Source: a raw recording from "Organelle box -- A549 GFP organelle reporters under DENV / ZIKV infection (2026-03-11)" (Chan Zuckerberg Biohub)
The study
Live A549 human lung adenocarcinoma cells, each well carrying one GFP-tagged organelle marker, are imaged in 3D every 6 h in two uninfected wells, a dengue-virus well and a Zika-virus well. The collection allows organelles to be compared across these conditions.

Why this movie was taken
It is one of nine fields with this marker from dengue well C1; nobody chose it for what it shows, and it may be uneventful. Left panel: GFP-tagged MAP1LC3B, a marker for autophagosomes, as the archive's maximum projection, which may not span the cells' whole depth (spinning-disk confocal, gamma 0.7, fixed contrast; brightest parts can saturate). Right panel: label-free phase of the same field, one plane, reconstructed from brightfield. No channel shows which cells are infected. Four frames, at 0, 6, 12 and 18 h after the first; filming began a few hours after virus was added, dose not given. 0.353 µm per pixel. Cells can move, divide or detach unseen between frames. No correction for bleaching, drift or focus was added. Fields of one well may overlap and are not independent replicates.

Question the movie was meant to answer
Does the amount or distribution of the MAP1LC3B signal, or the cells' shape and number, change over 18 h in a dengue-virus-treated well, and if so how?

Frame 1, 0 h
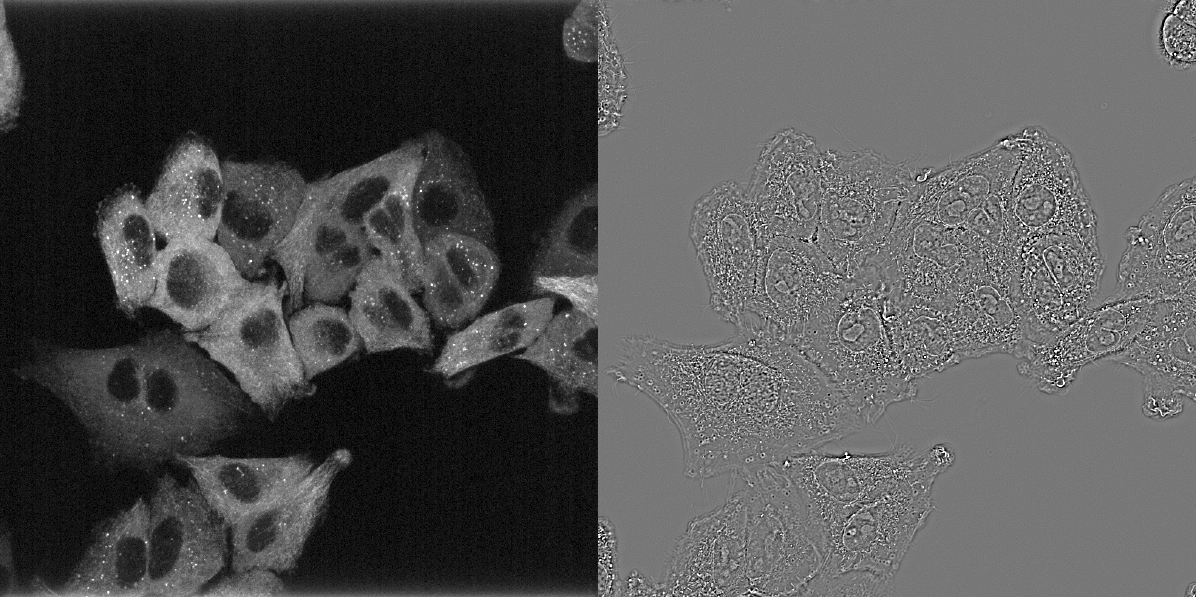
These A549 cells carry GFP-tagged LC3B, a protein that moves between two pools. Most of it sits unlipidated in the cytosol; when autophagy starts, some is coupled to phosphatidylethanolamine on growing autophagosome membranes and concentrates into puncta. Autophagosomes then fuse with lysosomes, where acid quenches GFP and the cargo is degraded, so the number of puncta reflects formation minus clearance, not autophagy rate alone. In other work, dengue virus, which replicates on remodelled ER, has been reported to trigger autophagy, exploit it to mobilise lipid, and later alter its flux. The movie asks whether this balance or cell health shifts.

At this point most LC3B is diffuse in the cytoplasm and weaker in the nuclei. Puncta are sparse and uneven: a few cells hold dozens, while neighbours with equally strong diffuse signal have almost none. This looks like variable basal autophagy; infection is probably too early to explain it, but no channel can exclude that. Streaks in some cells, notably along a tapering protrusion, may be LC3B associated with microtubules. The cells look healthy, spread in a cohesive island beside open substrate, with intact nuclei and nucleoli. One large, dimmer cell has two nuclei, suggesting an earlier failed cytokinesis.

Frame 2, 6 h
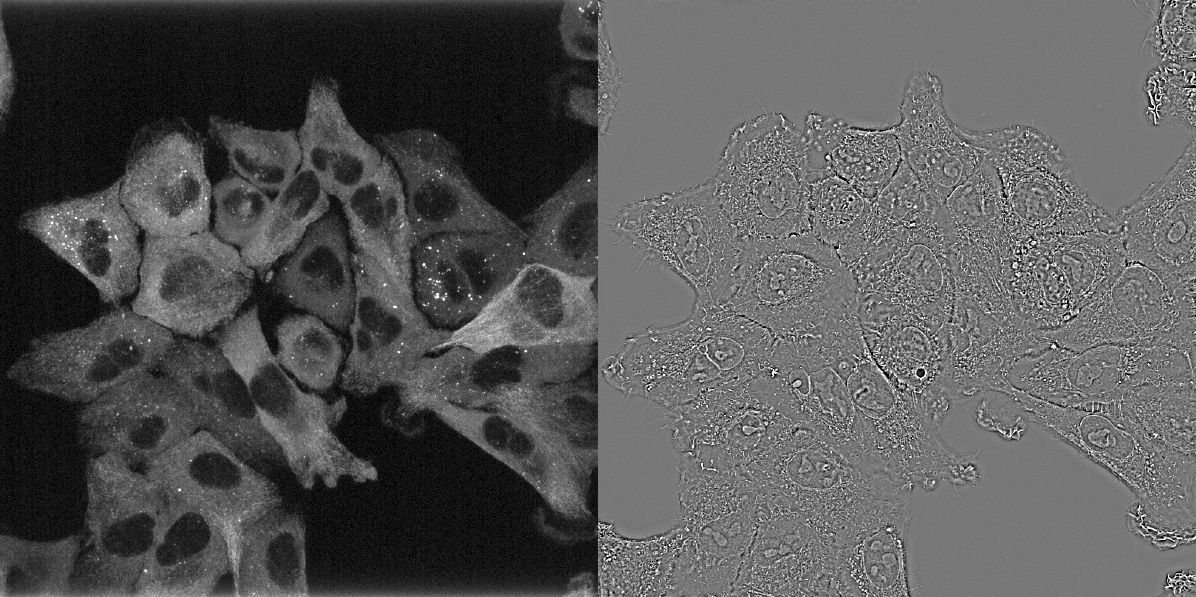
Autophagosomes have accumulated in one cell while they thin out across the field. At the right of the island, a cell with two apposed nuclei that already held scattered puncta now carries larger, brighter ones clustered beside one nucleus, nearly doubling its punctate signal over a dimmer diffuse pool; phase shows coarse vesicles there. LC3B may have moved onto autophagosomes carried inward along microtubules, toward where lysosomes usually gather. Faster formation or slower clearance would look alike, and dengue infection remains only one possible cause. Elsewhere the number of puncta hardly changes while the cells cover about 40% more area, so puncta per area fall by about a third. Spreading and newly arrived cells with few puncta may explain this, and it argues against a general early induction of autophagy. The leftmost island cell keeps many puncta.

The cells are migrating and spreading, with ruffled and lobed protrusions, and have closed the gap to the group below. About 33 cells are in view instead of about 25, through division, immigration or both; no mitosis was caught. None is clearly dying. The site of the large binucleate cell is now shared by three dim cells. One has two touching nuclei and could be the same cell, but its failed cytokinesis stays uncertain: the earlier nuclei could also have belonged to separating daughters.

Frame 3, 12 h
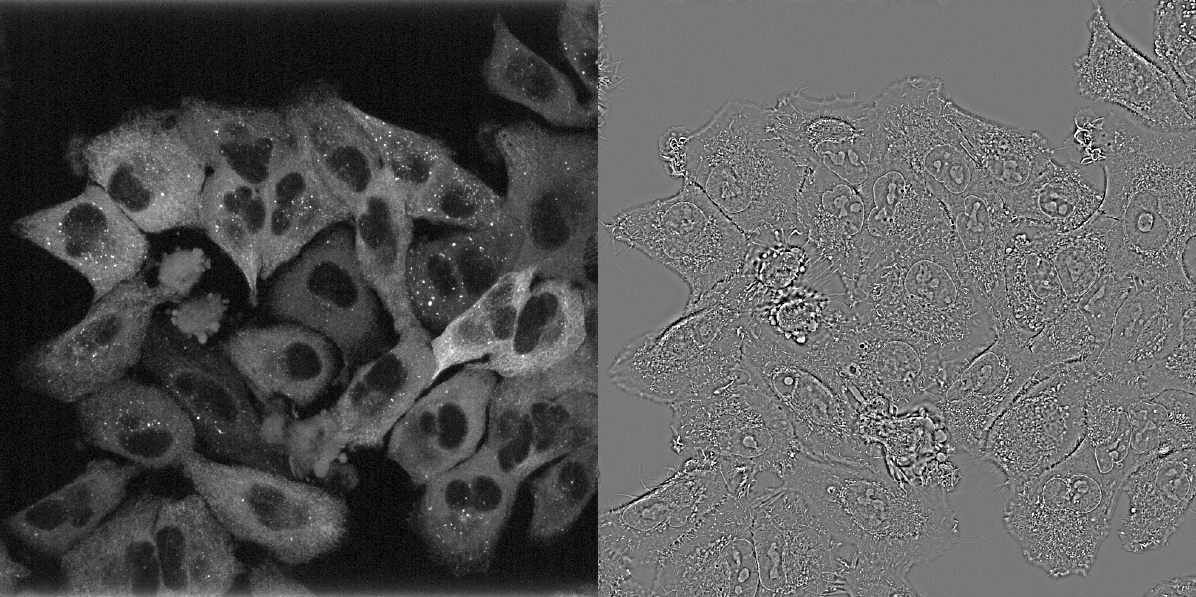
Autophagosome load recovers along the island's upper edge rather than rising everywhere. Small LC3 puncta have roughly doubled in density there since 6 h, which brings that edge back near its starting level, while the rest of the field is unchanged and many cells remain almost purely diffuse. In the strongly punctate binucleate cell on the right, the perinuclear cluster has loosened into scattered puncta, but their number and total signal are at least as high as before. The load was therefore redistributed, for instance by transport away from the cluster or by turnover at new sites, and there is no net clearance to see.

Shape changes are clearer. Where a bright spread cell lay at left, two similar-sized, rounded, blebbing cells sit side by side with LC3 filling them, almost no puncta and no clear nucleus, still tied to the substrate by fibres. They are probably daughters in late division, when polar blebbing is common, although apoptosis is possible; a similar blebbing pair appears in an uninfected well. Near the former lobed protrusion, a more irregular body with large blebs and crowded vesicles is retracting; it may be dying, detaching or rounding up. Neither event identifies dengue as the cause, and most cells remain well spread.

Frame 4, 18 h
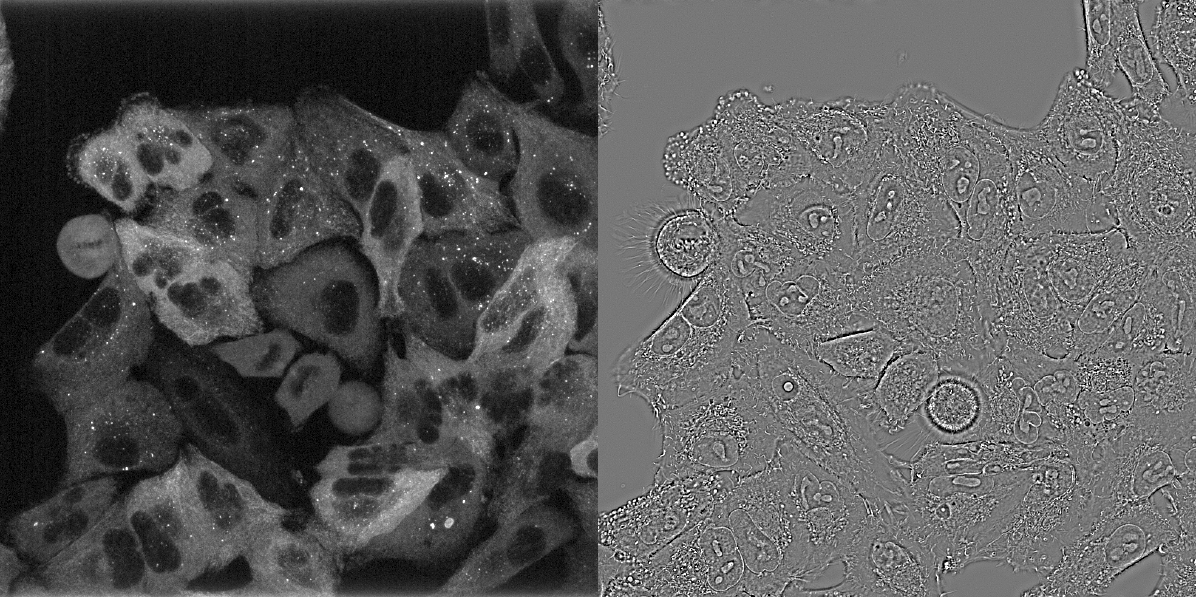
The island is still proliferating while autophagosome load stays mosaic. A rounded cell about 20 µm across at its left margin, anchored by radiating retraction fibres and crossed by a central band that excludes LC3, is probably in metaphase. It sits where the leftmost punctate cell lay and is probably that cell, so entry into mitosis would have emptied it of roughly 30 puncta. Two small, angular cells carry narrow dark bars parallel to their shared border and no visible nucleoli, as telophase or newly divided daughters would; they sit where a single cell lay. The round cell beside them is either mitotic or detaching. None of the four shows clear puncta, in line with the repression of autophagosome formation in mitosis [PMC7138195], although others find few puncta with flux still active [PMC5129964].

The blebbing pair seems to have respread as two bright cells with lobed nuclei, favouring division over apoptosis. A second such pair lies at the island's upper left, where one bright cell lay at 12 h, probably another division. The irregular body is gone; it may have become the round cell, divided or detached.

Puncta along the upper island are about as dense as at 12 h, though more are bright. In the strongly punctate right-hand cell they have become fewer and have shifted to the other side of its nuclei. One lower cell holds an LC3-rich body about 3 µm across with a slightly brighter rim, perhaps a swollen autophagic vacuole, engulfed debris or an aggregate. The cells have multiplied to about 45 in view without widespread death, and puncta per area have not risen above the starting level.

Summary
LC3 cycles between a soluble cytosolic pool and a lipidated pool on autophagosomes, which are later cleared by lysosomes, so puncta report formation minus clearance. At 0 h most cells hold diffuse LC3 with few puncta. By 6 h one binucleate cell at the island's right edge gathers large puncta beside its nuclei and nearly doubles its punctate signal; by 12 h these scatter without net loss, and by 18 h they are fewer and lie on the other side of the nuclei. Across the field, puncta per area fall between 0 and 6 h and recover partly, almost fully along the upper island.

Meanwhile the cells spread, close gaps and multiply from about 25 to about 45 in view, by eye, with immigration contributing; the area they cover rises from 45% to 75% of the field. A blebbing pair at 12 h, and at 18 h a probable metaphase cell, a probable newly divided pair and another bright pair, indicate division. The fate of the large binucleate cell at lower left is uncertain; a cell with two touching nuclei stays near its site.

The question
Partly answered. LC3 distribution changes within cells, most strongly in the right-hand cell from 6 h, but there is no net rise in autophagosomes: puncta, corrected for noise, number about 17 per 1000 µm² of cell at 0 h, 11 at 6 h, 13 at 12 h and 14 at 18 h. Diffuse signal varies greatly between cells, and its median dips slightly as cells spread. Cell number and crowding clearly increase across all frames, and shape changes mostly fit migration and division. Widespread death is not seen, although the irregular body at 12 h could have detached unseen.

The movie does not show a dengue effect. Infected cells are unmarked, and three fields from uninfected wells start at 15–22 puncta per 1000 µm² and end at 15–18, overlapping this field. Two other dengue fields rise only slightly (about 15 to 17 and 18 to 20). Strongly punctate cells, lobed nuclei and a blebbing pair occur in the uninfected wells too. Few fields from few wells cannot exclude a small or single-cell effect, and six-hour gaps cannot separate formation from clearance.

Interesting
1. The leftmost punctate cell probably becomes the metaphase cell at 18 h, losing roughly 30 puncta within 6 h, and the apparently newly divided cells also lack them. Autophagosome formation is reported to be repressed in mitosis [PMC7138195], while another study finds few puncta but active flux [PMC5129964]. Confidence is moderate, since the cell was not followed between frames and the projection may miss puncta in tall cells. Full-depth stacks every few minutes with a chromatin marker and an early marker such as ATG13 would test it.

2. Several bright cells have strongly lobed or multiple nuclear profiles at 18 h, including the probable daughters of the blebbing pair. These could be nuclei still reforming after mitosis, or missegregation producing abnormal nuclei. Lobed or paired nuclei are also present at 0 h and in uninfected wells, so they are probably a trait of this line and not a dengue effect. DNA and lamina labels, followed through division, would separate the causes.

3. One lower cell holds an LC3-rich body about 3 µm across with a brighter rim at 18 h, possibly a swollen autophagic vacuole, LC3 on an engulfed-debris phagosome, or a GFP aggregate. Confidence is low from one frame. LAMP1 and membrane labels, ATG16L1 mutants that separate canonical from single-membrane LC3 lipidation, and dengue NS3 or dsRNA staining would test its identity and any link to infection.

